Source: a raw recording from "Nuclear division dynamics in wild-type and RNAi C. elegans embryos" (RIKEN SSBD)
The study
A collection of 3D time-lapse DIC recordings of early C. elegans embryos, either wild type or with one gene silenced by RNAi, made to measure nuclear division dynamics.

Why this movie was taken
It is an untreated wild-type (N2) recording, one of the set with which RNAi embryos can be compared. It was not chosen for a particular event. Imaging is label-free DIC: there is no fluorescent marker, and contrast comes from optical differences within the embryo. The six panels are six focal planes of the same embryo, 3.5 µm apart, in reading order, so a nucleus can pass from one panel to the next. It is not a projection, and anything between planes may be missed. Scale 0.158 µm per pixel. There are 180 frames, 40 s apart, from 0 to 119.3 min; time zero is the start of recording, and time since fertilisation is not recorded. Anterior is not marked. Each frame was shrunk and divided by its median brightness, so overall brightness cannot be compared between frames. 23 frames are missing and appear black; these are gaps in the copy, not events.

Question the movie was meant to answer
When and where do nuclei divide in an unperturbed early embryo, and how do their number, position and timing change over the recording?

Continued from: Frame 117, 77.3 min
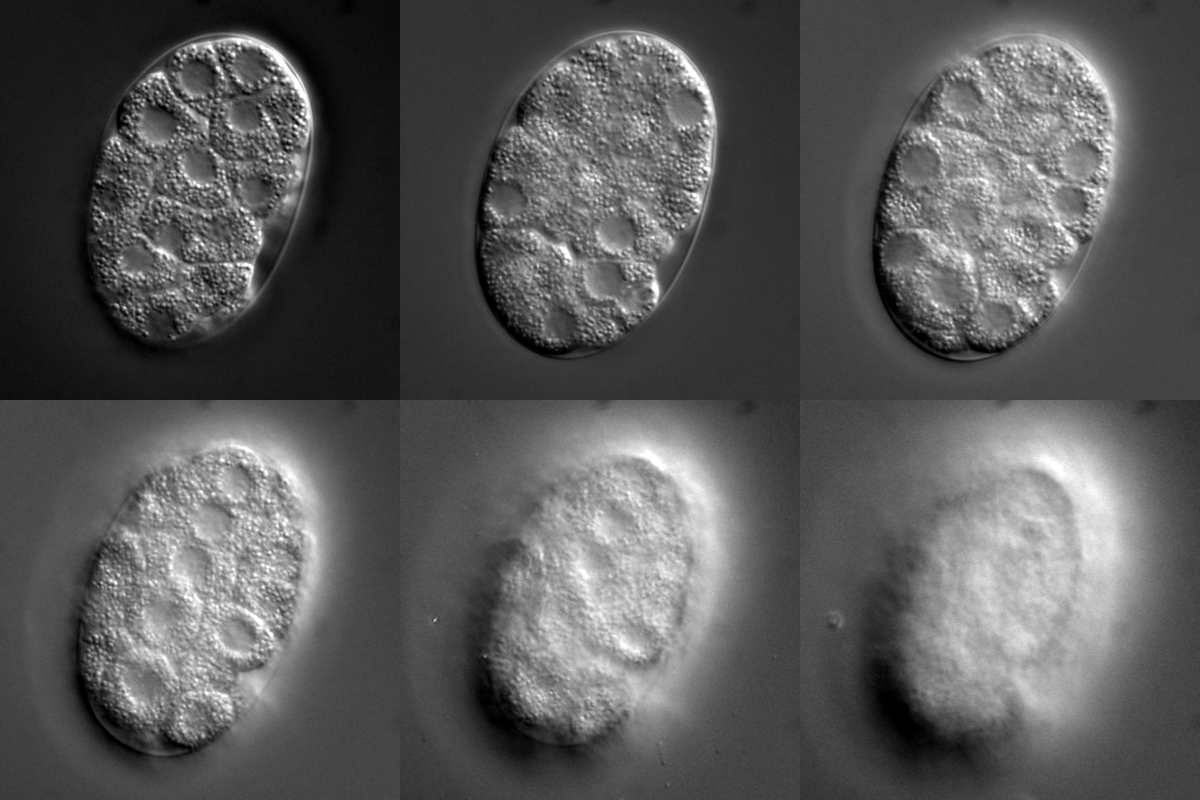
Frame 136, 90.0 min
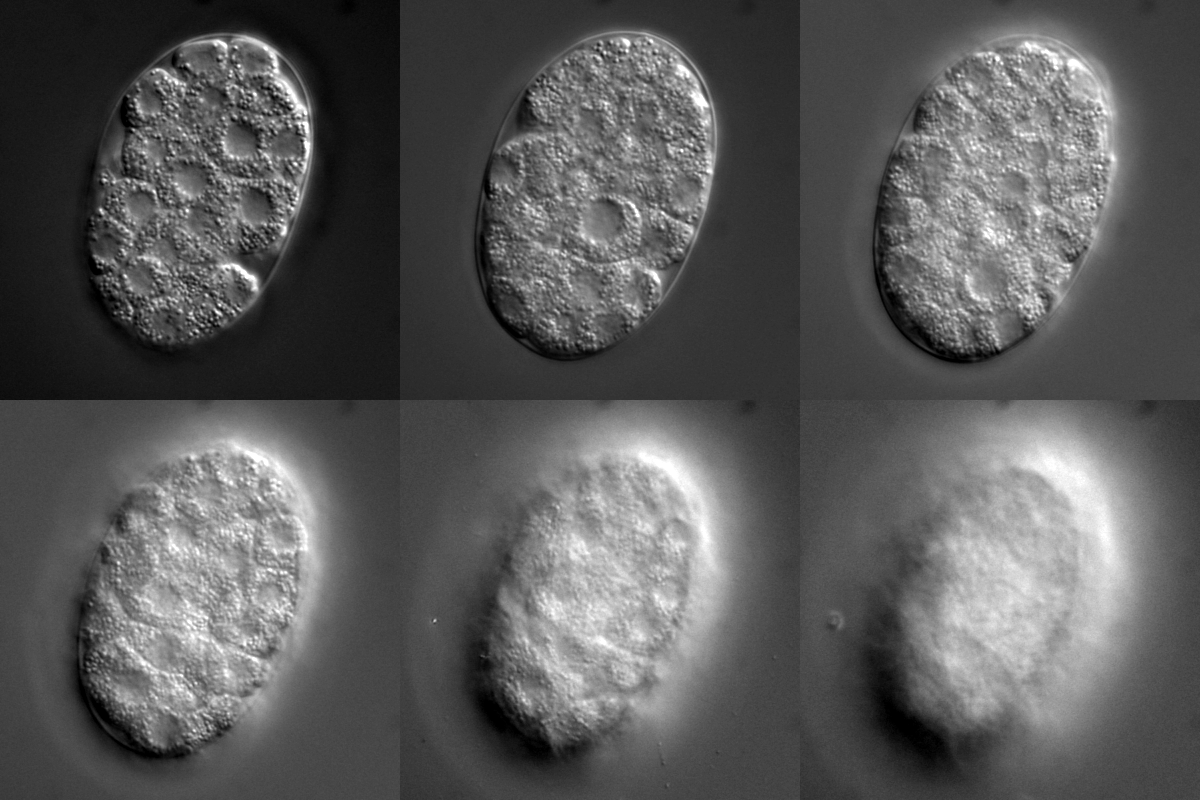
The C and AB lineages have divided again while gastrulation advances. Ca and Cp went first: their nuclei, in the deeper posterior planes, softened and stretched by 78.7 min, and smaller nuclei filled that region by 82.0–82.7 min, about 24 min after C's own breakdown. Round AB nuclei remain plentiful at 81.3 min, many have softened or become elongated clearings by 84.0–86.0 min, and smaller nuclei crowd the anterior and dorsal margins by 88.0–90.0 min. That puts about 23 min since the last AB breakdown, so the cycle continues to lengthen; if all sixteen divided, the embryo now has about 44 cells, although these planes do not allow a full count. Several larger ventral-side nuclei, those of the MS granddaughters, stay round throughout, preserving MS's lag.

Ea, with a large, sharply bounded nucleus, now sits near the embryo's centre, and Ep lies deeper and posterior. Both nuclei stayed sharp while the cells moved inward, fitting their known prolonged cycle, which includes the embryo's first G2 phase (PMC9641140). The ventral gap shrinks as an MS descendant spreads posteriorly and P4, small and undivided, bulges toward it. In other work mesodermal cells extend first over Ea and Ep, and AB, D-lineage and P4 cells follow (PMC3583717). A small cleft remains.

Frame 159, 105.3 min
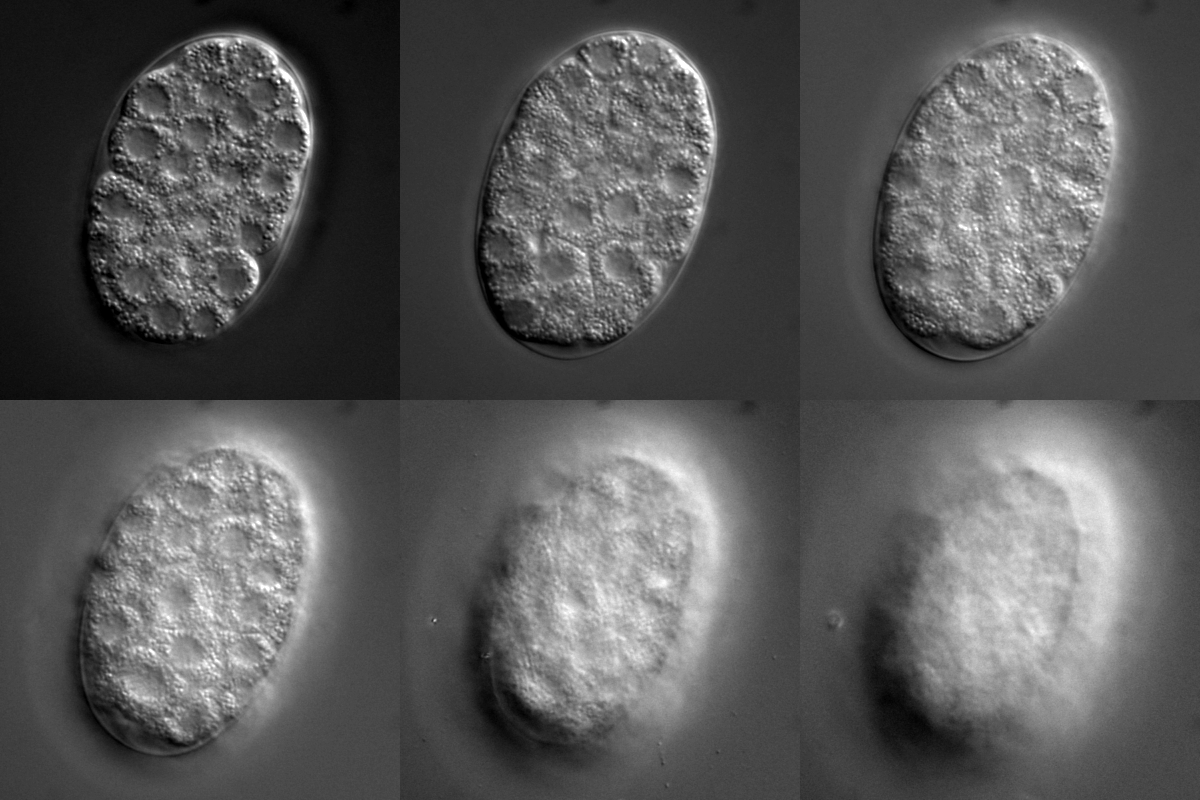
The internalised E lineage has divided from two cells to four as the embryo's ventral side closes. Ea's nucleus was sharply bounded at 92.0 min and only a diffuse patch remained by 92.6 min, fitting envelope breakdown about 39 min after its birth. Ep followed roughly three minutes later, its nucleus fading after 94.6 min and becoming a bar across the embryo by 96.6 min. New pairs of nuclei occupied both places by about 99 min, and by 104.6–105.3 min four lie in a two-by-two group in the central-posterior interior, probably the four E cells.

The MS granddaughters divide in the same interval, about ten minutes after AB: their large ventral nuclei lost their outlines one after another between about 93 and 99 min and were replaced by smaller ones. They are less synchronous than MSa and MSp were.

The AB nuclei reappear clearly in the deeper planes by 92.6–95.3 min and stay mostly round through 105.3 min, so their last mitosis is finished and the lengthened interphase continues.

The ventral cleft has narrowed to a thin gap. P4, which borders it, keeps a large, round nucleus and shows no furrow more than 40 min after its birth, as expected of a slow germline cycle.

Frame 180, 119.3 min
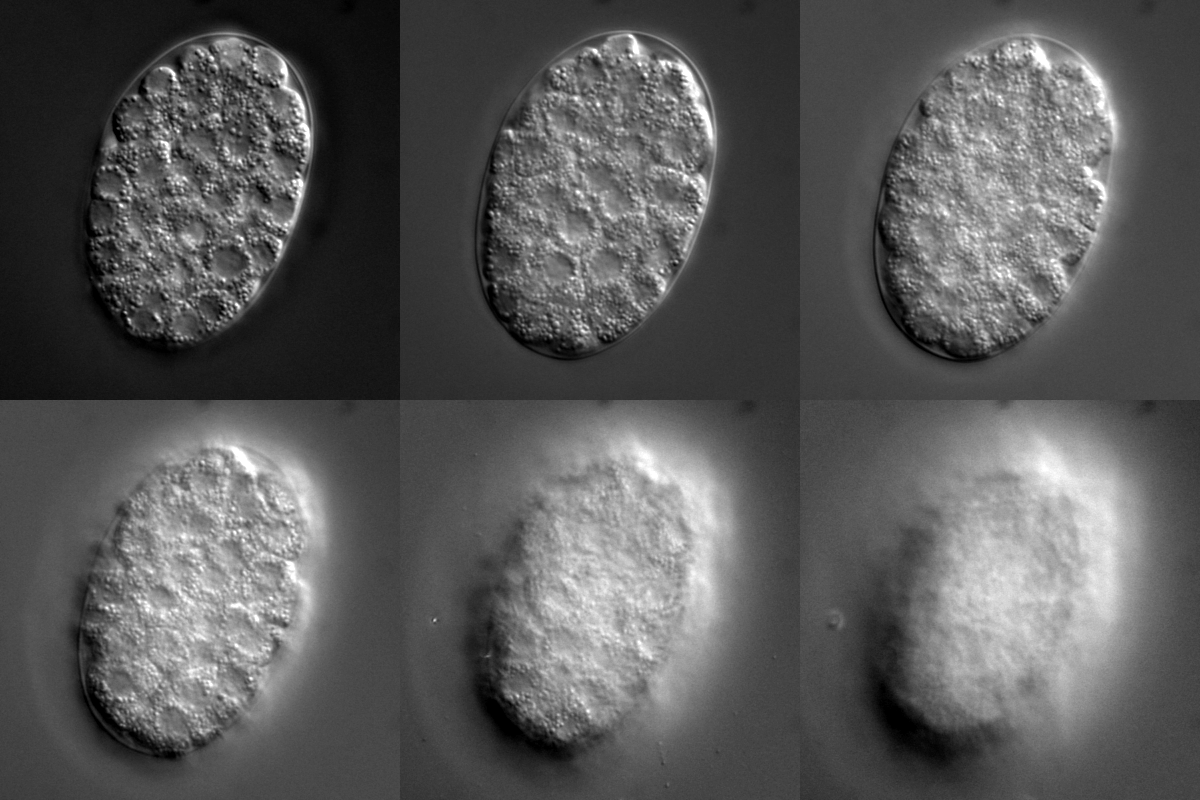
The AB lineage has entered, and probably largely passed through, another mitosis as gastrulation covers the ventral side. Round nuclei remain in many surface cells to about 112.7 min, then soften, and by 115.3–116.0 min the surface cells round into bulges with elongated clearings and deep notches between them, fitting spindles and high cortical tension around cytokinesis. By 119.3 min the anterior bulges are smaller, several with small nuclei. AB interphase has therefore lengthened again, to roughly 30 min between breakdowns. Completion and cell number are unresolved.

At the posterior tip, a deep cell, probably a C descendant, loses its large round nucleus by 108.0 min and a cleft appears by 110.0 min, so it is probably dividing on its own schedule.

The ventral gap has nearly closed. P4 has flattened, and its nucleus, still round about 55 min after its birth, has moved some 3–4 µm further inside since about 112 min; it is probably ingressing, as P4 is known to do. The two-by-two group of round nuclei persists in the central-posterior interior, which supports the E division and suggests the four E cells remain in a long interphase.

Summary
The embryo cuts one large egg into smaller cells without growing. Polarity and spindle position set daughter size and contacts, and each lineage then keeps its own division clock. The pronuclear pair lost its envelopes by about 2.7 min, the first furrow was ingressing by 4.7 min, and AB and P1 were separate by 6.0 min. AB entered mitosis near 16 min and P1 near 18 min, making four cells by 20.7 min. The two AB daughters divided together from about 30 min, followed by EMS at 33 and P2 at 36 min, giving eight cells by 39.3 min. AB cells started again near 44 min, MS and E near 49–51 min, and C near 55 min. The next AB round began near 61 min, and P3 split into D and P4 by 64 min. MSa and MSp followed at 71 min, making 26 cells, and from about 72 min Ea and Ep moved inward. They were covered by neighbours, then divided inside near 92–96 min. Further AB rounds began near 84 and 114 min, and by 119.3 min the ventral gap had nearly closed. DIC shows nuclei, furrows and packing; the polarity proteins, Notch, Wnt, myosin and cortical flows come from other work.

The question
The movie answers this clearly to about 75 min and partly afterwards. Nuclei go from a central pronuclear pair to two, four (24.7 min), seven (37.3 min), fourteen (56.7 min) and 26 (74.6 min), first along the long axis, then also through depth. AB cells lead most rounds: P1 lags by about 2 min, then EMS by 3 and P2 by 6, then MS by 5 and C by about 11, then MSa and MSp by 10. P3 divides almost with the third of these later AB rounds, and Ca and Cp (79 min) slip ahead of the next. AB breakdown intervals lengthen from about 14 to 15, 17, 23 and roughly 30 min, whereas Ea and Ep wait about 40 min and P4 does not divide in at least 55 min. By 119.3 min many small nuclei lie peripherally and a few large ones inside. Full counts and most individual identities after about 80 min are unresolved, because of depth limits.

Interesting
1. Furrows close unevenly. The zygote's was deeper on one flank at 5.3 min, AB's (18.0–19.3 min) cut deep planes before shallow ones, P1's (20.0–20.7 min) did likewise, and EMS's began at its free margin. Cell contacts may restrain the ring, but the zygote has none, so contacts cannot be the whole cause. The asymmetry is fairly certain, its cause is not. Image myosin and membrane in 3D, with and without neighbours.

2. The four-cell embryo repacks before mitosis. From 24.7 to 28.0 min, ABp moves centrally while EMS narrows along the shell. This could reflect changing adhesion and tension; a roll of the whole embryo is less likely, since both nuclei keep nearly the same depth. The change is certain, the mechanism is not. Track membranes and a shell landmark, then perturb cadherin or remove the shell.

3. The ventral gap opens at about 72 min, while MSa and MSp are finishing mitosis and about 19 min after Ea and Ep were born. In other work, apical myosin contractions in Ea and Ep strengthen at about 18 min, as the mesodermal neighbours leave mitosis (PMC3583717). Mitotic rounding might loosen contacts and ease ingression, or both may simply follow their own clocks. The coincidence is fairly certain, causation is a guess. Delay MS division, for example by laser, and measure E movement and apical myosin.

